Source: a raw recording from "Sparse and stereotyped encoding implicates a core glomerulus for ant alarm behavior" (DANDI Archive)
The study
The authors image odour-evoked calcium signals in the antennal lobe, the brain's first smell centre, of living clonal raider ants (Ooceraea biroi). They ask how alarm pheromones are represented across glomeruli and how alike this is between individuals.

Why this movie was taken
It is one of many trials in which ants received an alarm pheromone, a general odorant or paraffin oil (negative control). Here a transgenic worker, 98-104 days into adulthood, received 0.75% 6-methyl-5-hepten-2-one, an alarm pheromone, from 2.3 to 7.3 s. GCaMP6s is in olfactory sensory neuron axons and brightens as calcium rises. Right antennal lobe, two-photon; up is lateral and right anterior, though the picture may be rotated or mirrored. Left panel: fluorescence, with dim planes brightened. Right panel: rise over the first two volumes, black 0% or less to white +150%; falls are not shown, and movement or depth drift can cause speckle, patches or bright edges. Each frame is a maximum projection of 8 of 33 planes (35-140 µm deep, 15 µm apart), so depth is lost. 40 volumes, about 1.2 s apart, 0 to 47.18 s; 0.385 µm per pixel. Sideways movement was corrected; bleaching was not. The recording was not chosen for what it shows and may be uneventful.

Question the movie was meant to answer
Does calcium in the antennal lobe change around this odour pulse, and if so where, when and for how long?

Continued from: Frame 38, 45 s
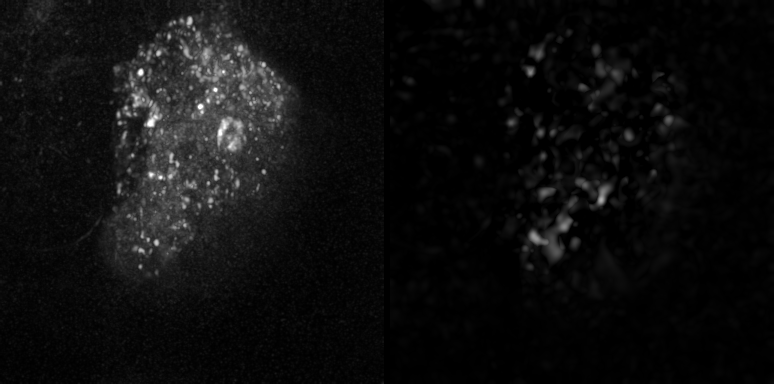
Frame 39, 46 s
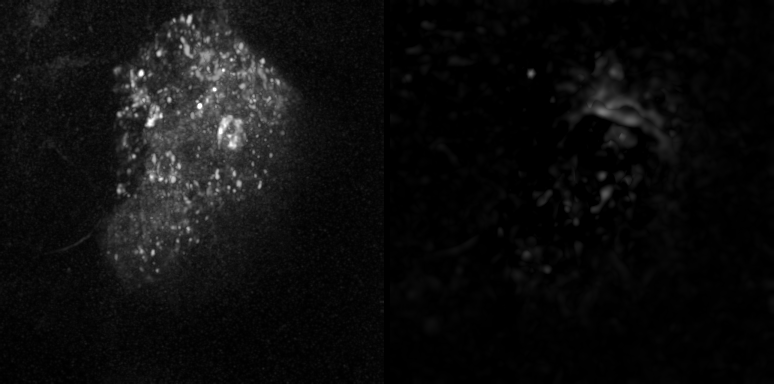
The brain has probably slid further back towards its pre-odour depth, completing for most of the lobe the return that was only partial at 45 s. The lower lobe and the margin now resemble their pre-odour state more closely than at any time since 39 s, and most of the small rises scattered over the lobe and nearly all the lower-lobe patches collapse with them. GCaMP6s would not normally clear calcium from so many sites that fast. As at 39 s, the arched band goes the other way, reappearing as two adjoining strands with a sharp inner edge, so this part of the lobe is displaced separately. The strand outside the lobe also sharpens, and the lower-lobe puncta regroup.

One punctum towards the upper end of the margin keeps its modest rise, which now stands out because its neighbours have faded; it is neither of the two former candidates, and both of those are back at baseline. The ring-like glomerulus shows only a faint rise over much of its outline, with its rim still clear; weak spontaneous calcium or a new slice could explain this. Some 39 s after offset, there is no pheromone-locked response.

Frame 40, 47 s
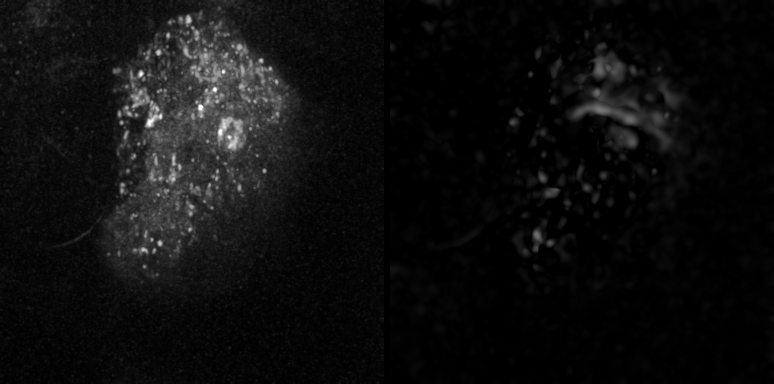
The brain probably shifts once more as the recording ends, and about 40 s after odour offset the sensory axons still show no pheromone-locked response. Within one volume, small rises return across the lobe, the arched band's two strands merge into one smoother strand, and the paired upper-lobe patches reappear. A spontaneous burst could brighten some axons this fast, but the lower-lobe puncta also regroup and the strand outside the lobe becomes clearer, so newly sampled tissue fits better. The upper marginal punctum that stood out at 46 s loses most of its rise.

The ring-like glomerulus strengthens over much of its outline as its profile fills in; spontaneous calcium remains possible, as does a new slice.

Over the whole trial, the two marginal sites rose during the pulse, but similar rises recurred without odour. A small or brief response could be hidden beneath the movement, but none is established, so neither its place nor its duration can be given.

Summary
Sensory neurons carry odour signals from the antenna into the antennal lobe, where axons sharing a receptor generally converge on one glomerulus. Spikes open calcium channels at their terminals, so GCaMP6s should brighten an active glomerulus as a unit.

The tissue was already moving before odour: a strand outside the lobe nearly vanished at 1 s. At about 2.4 s an arched, sharp-edged band appeared across many glomeruli, probably because the brain shifted in depth. Two marginal sites brightened during the pulse and lost about half their rise near 7.3 s, as driven axons might, but rebounded by 11 s and again at 25 to 28 s. The elongated site also returned to pulse-like strength at 33, 35, 41 and 44 s, when the round one reached at most half of its own. Puncta, the outlying strand and the band often changed with them. Lobe fluorescence sank by about a sixth by 18 s, partly through bleaching, then stepped up at 24 to 25 s, mostly in the lower lobe, where patches persisted for over ten seconds. The brain shifted strongly at 33 and 35 s and returned closest to its starting depth at 38 to 39 s and 46 s. The central ring-like glomerulus rose repeatedly from about 17 s, sometimes nearly whole (28 to 35 s, 44 s). Movement probably explains most of these changes; spontaneous calcium may contribute.

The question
This movie does not clearly answer the question. Fluorescence rises around the pulse, but I cannot establish an odour-evoked calcium response, so I can assign it neither a glomerulus nor a duration. The best candidates are the two marginal sites, which climb through 6 s to a rise of roughly 110 to 120% and fall to about half by 7.3 to 8 s. Against them, both recur without odour (11 and 25 to 28 s), and rapid collapse and return at 41 to 45 s favours movement. Two further recordings from the same ant do not settle it. In a second trial at this dose both sites rose during the pulse and fell by its end, but dipped sharply for one volume in between and came back at 10 and 13 to 16 s. In a trial with a sixteen-fold stronger source they stayed nearly flat throughout the pulse and rose only from about 12 s, which argues against a simple dose-driven response. The ring-like glomerulus rises as a unit, but too late to be clearly linked to the pulse. A small, brief or deep response could be hidden, so this is not evidence that the pheromone is undetected.

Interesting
1. The ring-like glomerulus brightens nearly as a unit long after odour (34 and 41 s), and it also rises late in both other recordings from this ant. Its axons may fire spontaneously, or the lobe may drift so that a new slice is sampled. Confidence in calcium is low. Odour-free recordings with finer depth steps and a calcium-insensitive reference reporter would separate these.

2. The brain keeps moving, and different parts move differently: at 39 and 46 s most of the lobe is near its starting state while the arched band reappears. Its first appearance at valve onset is weak evidence of a reaction to odour, because the first two volumes define the baseline and any drift first shows in the third. Confidence in displacement is moderate to high; in any link to odour, low. Filming legs and antennae while alternating pheromone, paraffin oil and no-valve trials, with a longer baseline, would test it.

3. Much of the axonal fluorescence sits in discrete puncta, already bright at rest. These could be terminal swellings with high resting calcium, or reporter aggregates accumulated with age. The pattern is clear; its cause is uncertain. Co-staining for GCaMP and presynaptic proteins in young and old workers, plus pharmacological block of spiking, would help distinguish them.

